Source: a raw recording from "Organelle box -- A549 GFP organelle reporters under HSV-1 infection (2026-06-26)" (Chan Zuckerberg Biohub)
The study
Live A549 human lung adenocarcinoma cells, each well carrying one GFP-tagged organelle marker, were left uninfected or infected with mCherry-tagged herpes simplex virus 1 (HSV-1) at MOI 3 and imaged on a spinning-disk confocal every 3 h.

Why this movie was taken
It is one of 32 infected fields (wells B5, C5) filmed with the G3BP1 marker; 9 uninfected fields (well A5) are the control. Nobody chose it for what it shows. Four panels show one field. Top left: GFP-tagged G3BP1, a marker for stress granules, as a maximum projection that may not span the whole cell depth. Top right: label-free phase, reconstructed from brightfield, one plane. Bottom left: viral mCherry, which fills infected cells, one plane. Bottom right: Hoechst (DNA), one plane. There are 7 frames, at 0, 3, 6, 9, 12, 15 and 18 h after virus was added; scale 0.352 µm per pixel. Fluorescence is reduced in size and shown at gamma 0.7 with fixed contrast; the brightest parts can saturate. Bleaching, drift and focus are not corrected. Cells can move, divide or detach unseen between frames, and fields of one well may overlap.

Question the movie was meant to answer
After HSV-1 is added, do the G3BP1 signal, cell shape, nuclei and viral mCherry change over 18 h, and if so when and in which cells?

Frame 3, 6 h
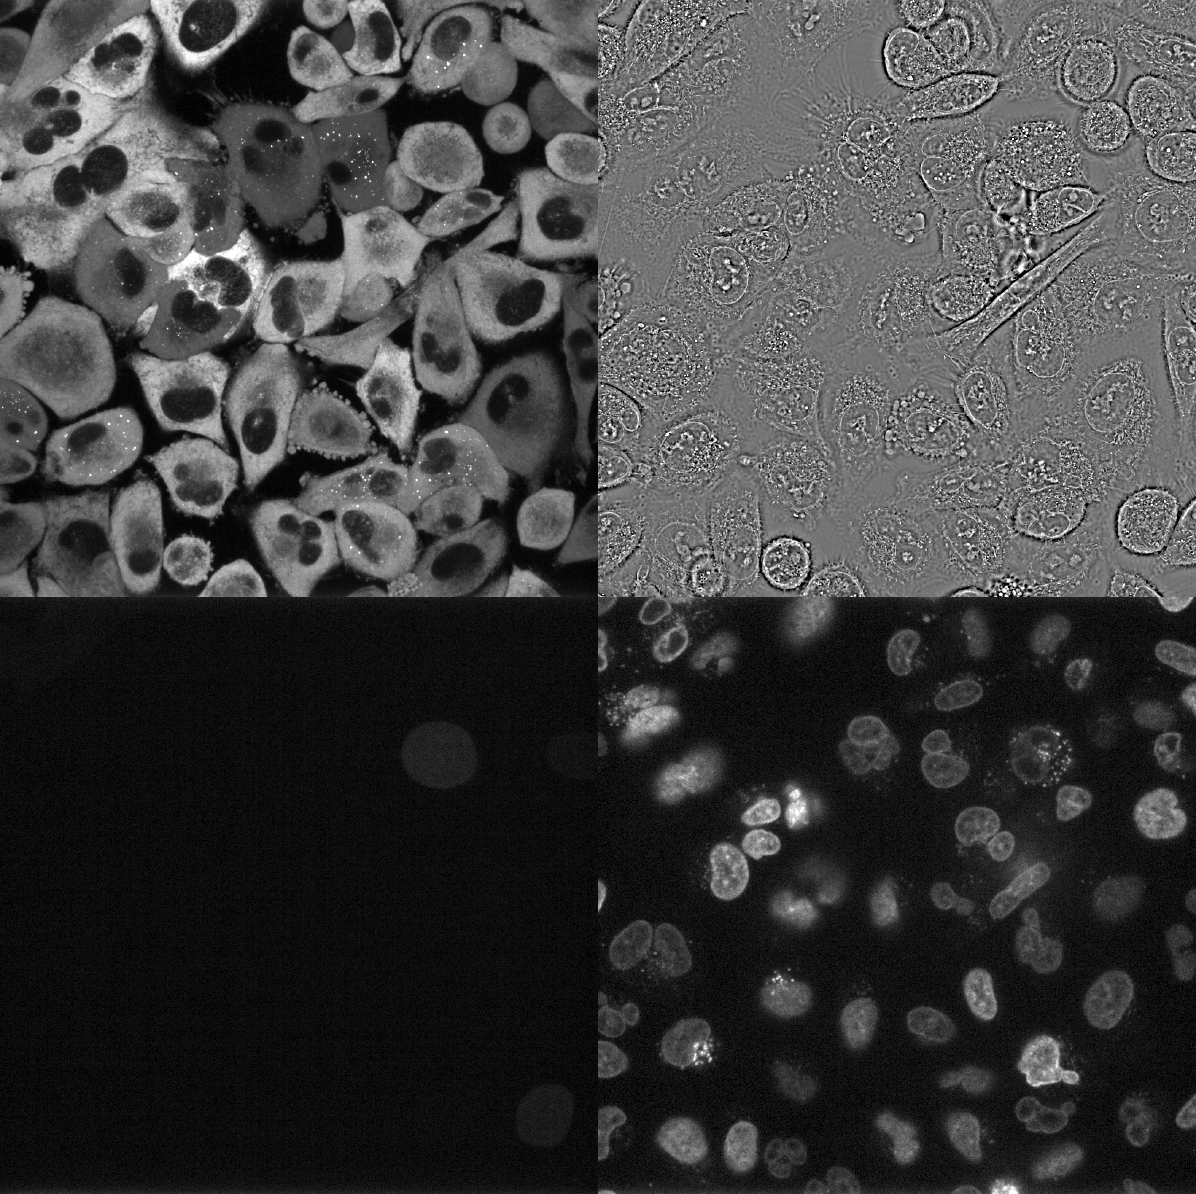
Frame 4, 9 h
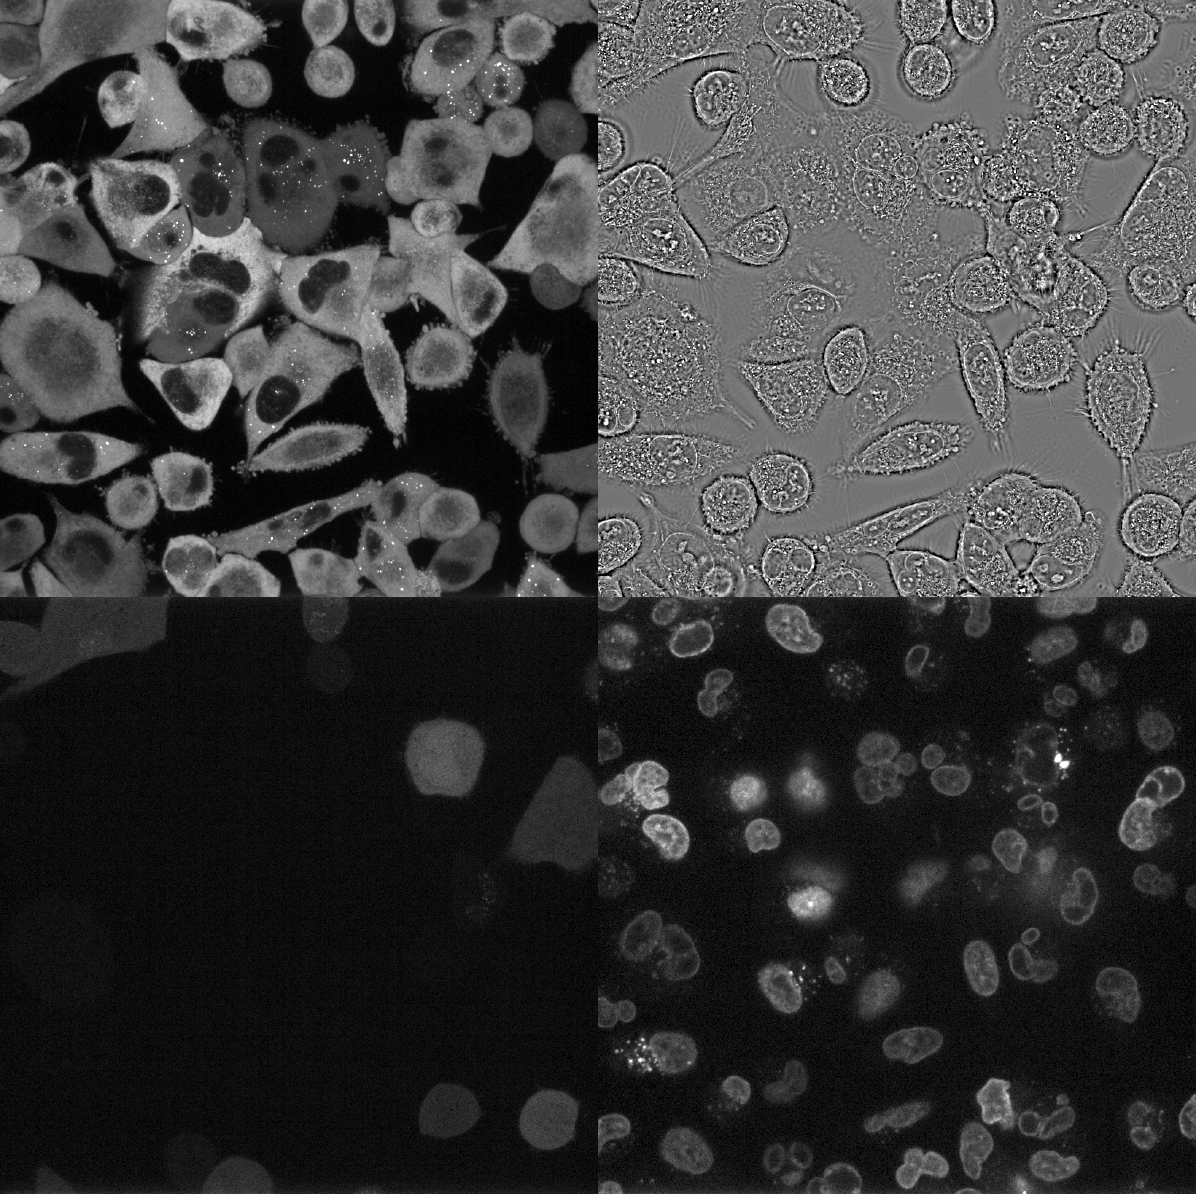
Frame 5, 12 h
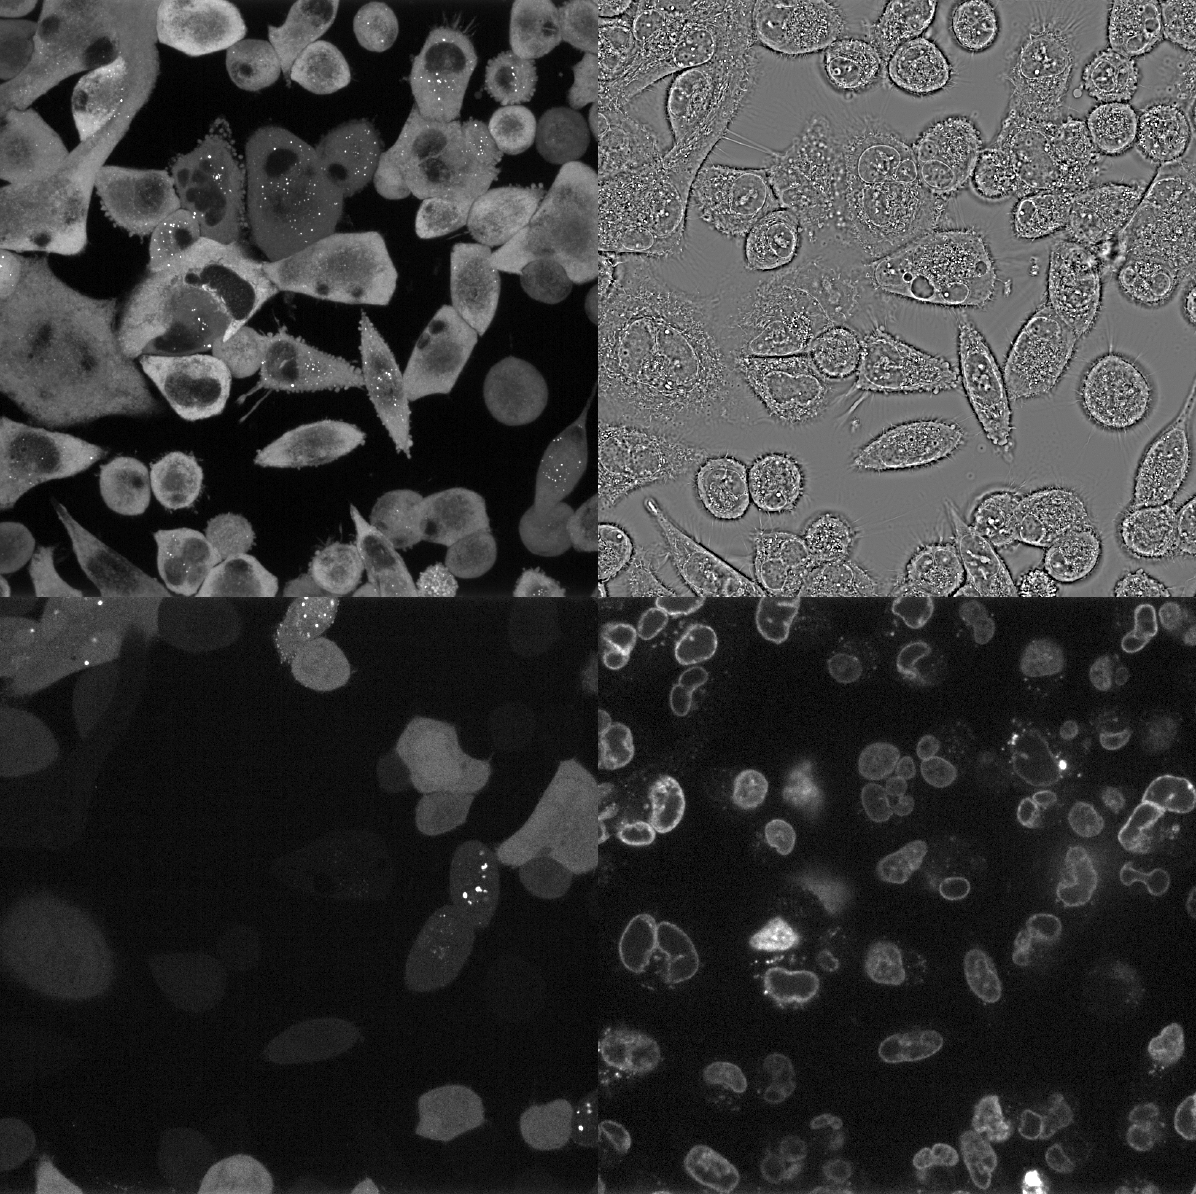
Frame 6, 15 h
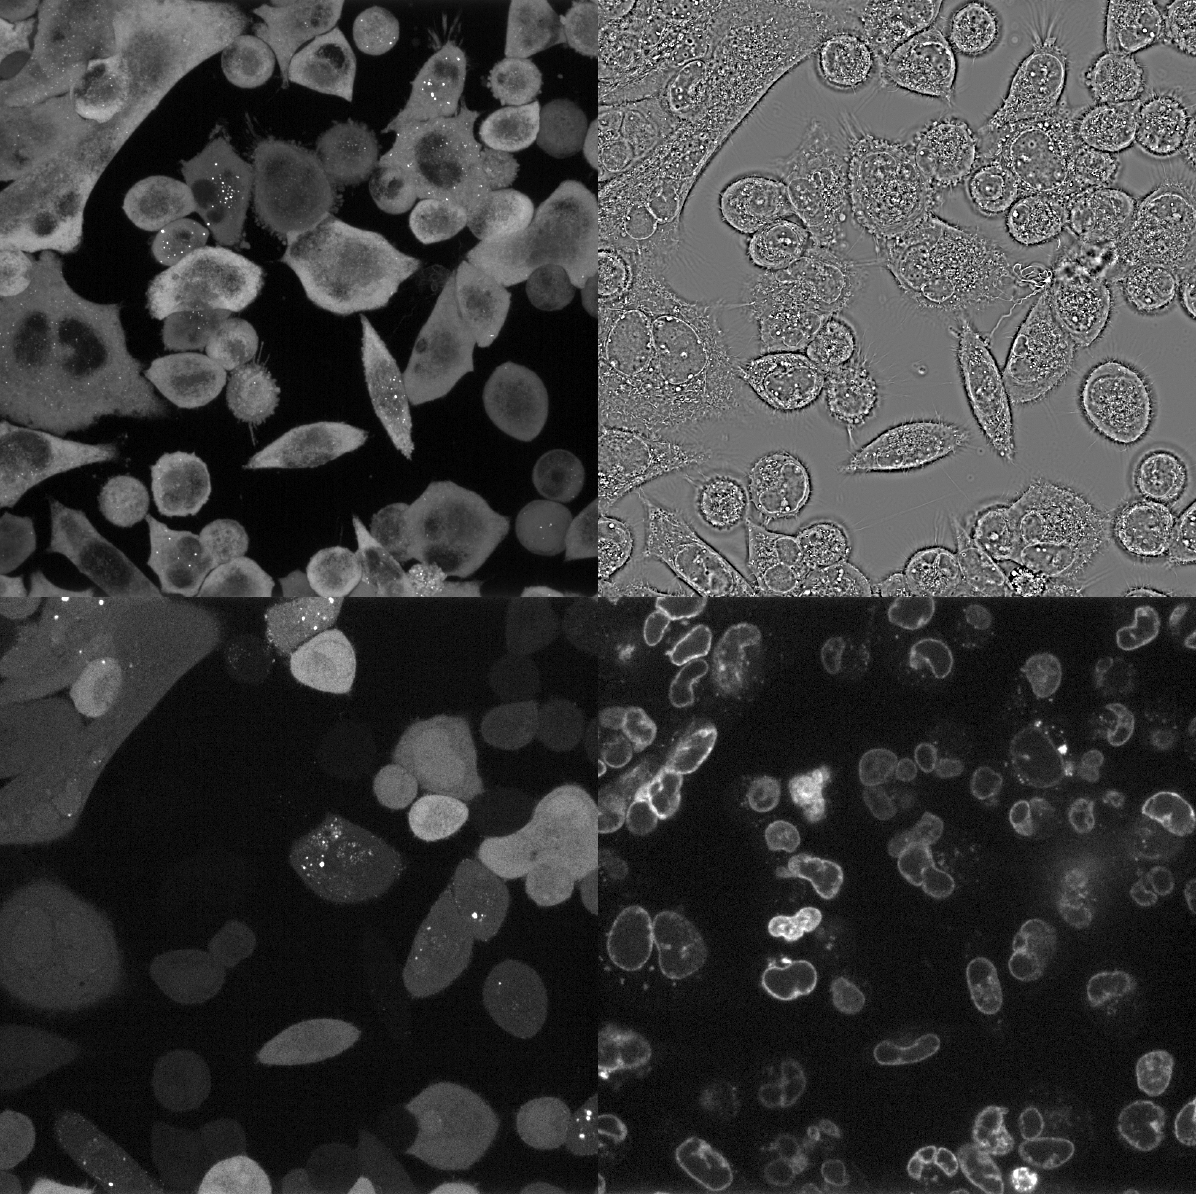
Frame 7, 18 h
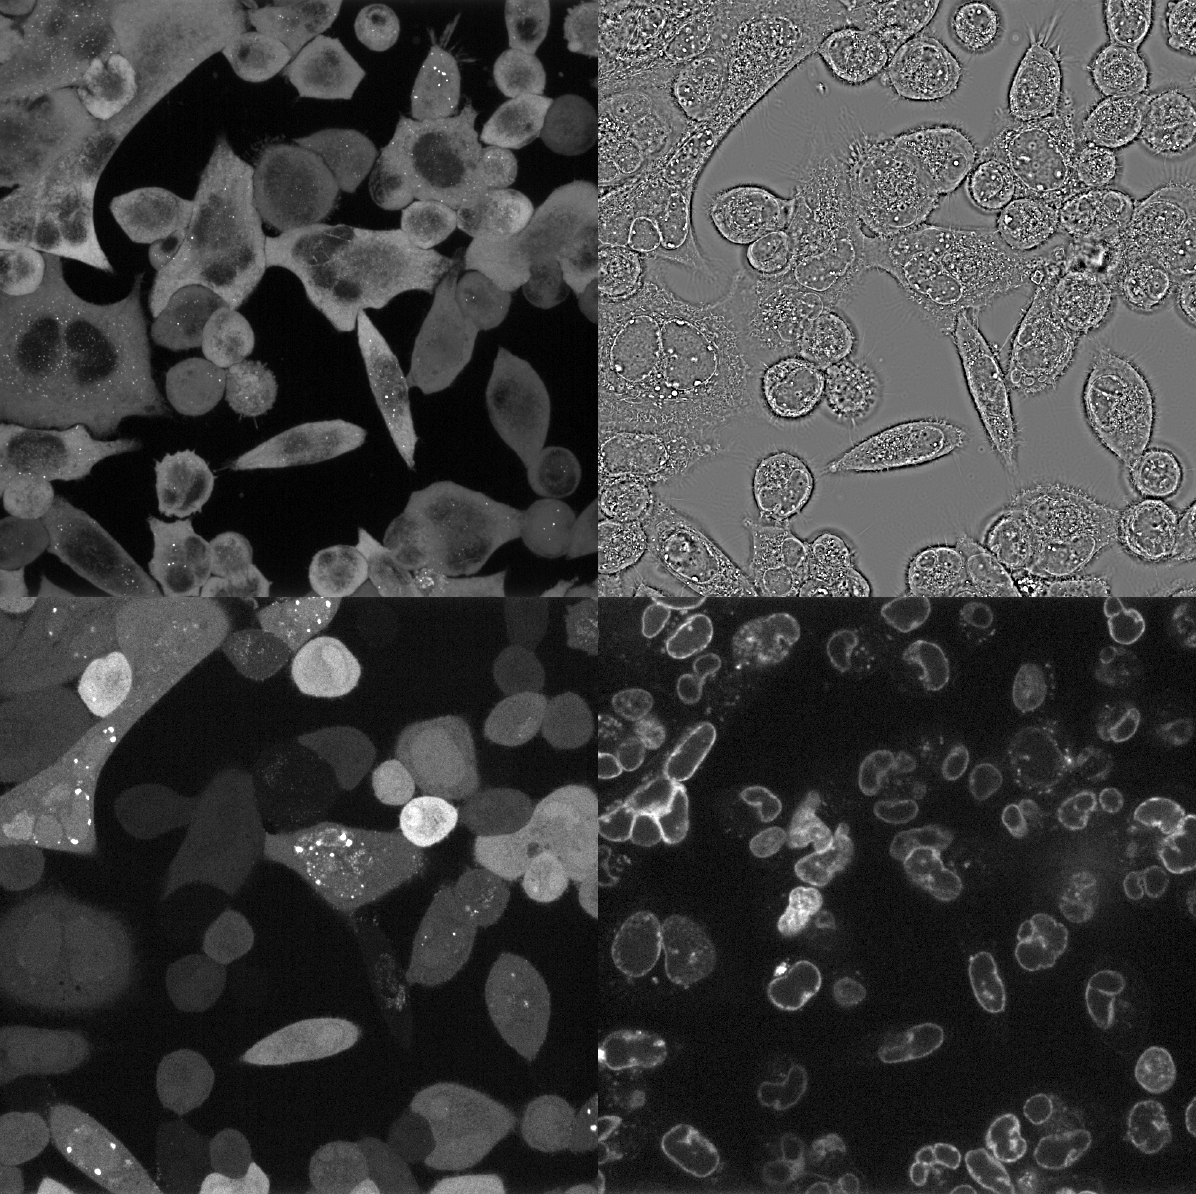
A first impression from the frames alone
Stress granules dissolve before or as viral mCherry appears in the same cell. Seen: the large weak expresser holds many foci at 6-12 h, has lost most of them and contracted by 15 h while mCherry is near background, and is positive at 18 h. The spiky cell loses most foci on rounding and is faintly positive at 15 h. Inference: granules may mark a reversible translational block in cells already infected but delayed, with mCherry following its release. This order is more informative than a simple inverse association. Known: ICP34.5, Us11 and vhs can each oppose granule formation. The 3 h interval and mCherry maturation blur the order, and secondary infection of a recovering bystander is possible.

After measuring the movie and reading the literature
Stress-granule loss sometimes, not always, precedes viral signal
Among 15 herpes-exposed lung cells that held bright clumps of the stress-granule protein G3BP1 and later turned red with virus, 8 lost the clumps in the 3-hour step before or during the appearance of red (only 2 to 4 of them clearly before) and 7 still had clumps as red appeared, so losing the clumps is not a required first step.

The tests that would settle cause could not be run: there is no immediate-early reporter, no translation readout, no mutant virus, and frames are 3 h apart. The tests of order that could be run came out mixed.

A549 cells exposed to mCherry HSV-1 develop bright G3BP1 foci from about 3-6 h, mostly before they show reporter. The first reader saw two cells lose these foci before turning red. For the large weak expresser this is real: 10, 21 and 33 foci at 6, 9 and 12 h, none at 15 h with mCherry at background (0.9), then positive at 18 h (15.2). Its GFP level stays similar, a neighbour keeps foci in that frame, and foci transplanted into its 15 h image are nearly all recovered. A projection missing the top of the rounded cell is not fully excluded, though other cells round and keep foci. The spiky cell has at most 7 foci and is at background at 15 h, not faintly positive; the faint cell is the adjacent spindle, which keeps its foci.

I followed 25 focus-bearing cells in four infected fields from both wells. Fifteen turned red: four lost foci one frame earlier, four in the same interval, seven kept all or part of them. Of the four early losers only two had mCherry within background at that frame. Ten never clearly turned red; eight kept foci as far as they could be followed and two lost most or all. One cell regained foci while red, and two others, outside the 25, gained foci when already red. Shuffling onset times gives p=0.046 for loss at or just before onset, 0.09 for strict precedence, and 0.30 within the red cells. Cells were hand-picked, and fields may overlap, so even the lowest value is fragile. The one uninfected field examined by cluster has few focus-rich cells, but the detector also finds a background of GFP texture there.

The narrow conclusion is that, in these 25 cells, focus loss loosely accompanies reporter onset in some and is not required for it. A reversible translational block in an already infected cell is one possible cause; a recovering bystander infected later, or reporter maturation delay, would look the same. Single-plane mCherry may also miss weak early signal.

HSV antagonism of stress granules is established, bystander G3BP1 granules are known with feline calicivirus, and live dissolution during infection is published for SFV and MHV. I found no per-cell order against an HSV-1 reporter, but one relevant paper could not be opened. This is a mixed case of a known kind.

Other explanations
1. Reversible block in already infected cells, reporter following its release (first reader; about 15% as the main rule). For: B11a, B11e. Against: 7/15 express reporter with foci present; strict precedence p=0.09, and 0.36 within positive cells; reporter maturation and detection delay alone can turn 'simultaneous' into 'before'. Hoechst gives no decisive early sign by eye.
2. Bystander or paracrine granules that clear by themselves, with secondary infection later (about 30%, overlaps the best explanation). For: C1a, C1b and C1c hold foci for 12 h without reporter; C14a loses all foci without reporter; feline calicivirus precedent. Against: MOI 3 makes delayed or abortive infection equally possible; the published paracrine foci clear in 20 min once stimulus is removed, and persistence here needs continued stimulus.
3. Projection, focus or rounding hides foci (about 7% for B11a; higher for the spiky cell). Both round as foci go, and a maximum projection that misses the upper part of a rounded cell could produce the loss. Against: C1c and C14a (12 h) keep foci when rounded, a neighbour keeps foci in the same frame, and injected foci are recovered. Injection tests contrast only; it cannot test missed depth. Hoechst and mCherry are single planes, so weak early mCherry out of plane could be missed and give false 'before' calls.
4. Bleaching or fixed contrast: unlikely (<5%); foci remain to 18 h in the same fields.
5. Tracking swap at 3 h spacing: unlikely for B11a, possible in crowded cells such as B5d.

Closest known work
NEAREST: PMC4810271 (passages opened), review: stress granules do not accumulate after wild-type HSV-1 F/KOS, vhs-defective HSV-1 gives late spontaneous granules, HSV-2 vhs disrupts arsenite granules, and vhs/ICP34.5/gB/Us11 act at successive times. Same: herpesvirus opposes granules. What is left as new: only the mixed per-cell order of G3BP1-focus loss against an HSV-1 reporter (8/15 lost, 7/15 kept), not seen in the passages read.
PMC13497286 (passages opened): G3BP1-GFP imaged every 10 min; granules form then dissolve during SFV and MHV infection. Same: live dissolution during infection. Differs: RNA viruses, population counts.
PMC8976915 (passages opened): feline calicivirus bystander cells form G3BP1 paracrine granules. Same: granules in reporter-negative neighbours. Differs: virus; no later conversion followed in the passages read.
PMC6821131 (passages opened): vhs limits dsRNA and PKR activation; vhs-null virus triggers granules. Background.
PMC11083458 (passages opened): vhs homologues expressed alone and G3BP1 granules. Background.
PMC6570482 (abstract only): HSV-1 live imaging and heterogeneity; no granules in the abstract.
PMC6052315 (Burgess and Mohr 2018, HSV-1 vhs and granules): not in the open collection, so not excluded as a precedent.

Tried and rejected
Whole-field counts are dominated by GFP texture at 0-3 h and in controls, so cells were tracked. B11c was dropped as its 18 h identity is ambiguous (foci visible to 15 h, bright positive cell at 18 h). C14b (11 foci at 9 h, no usable 12 h position, 1 at 15 h with mCherry 46), C14c and C14g (no trackable focus phase before mCherry) were measured but left out of the 25; the last two run against the reading. Positions and radii were set by hand after seeing the images, so selection was not blind; circles may include a neighbour's foci, and some cells lie at the image edge. Hoechst margination was judged only by eye. Most infected fields (28 of 32) were not opened. The permutation tests were run only at the mCherry threshold of 4.

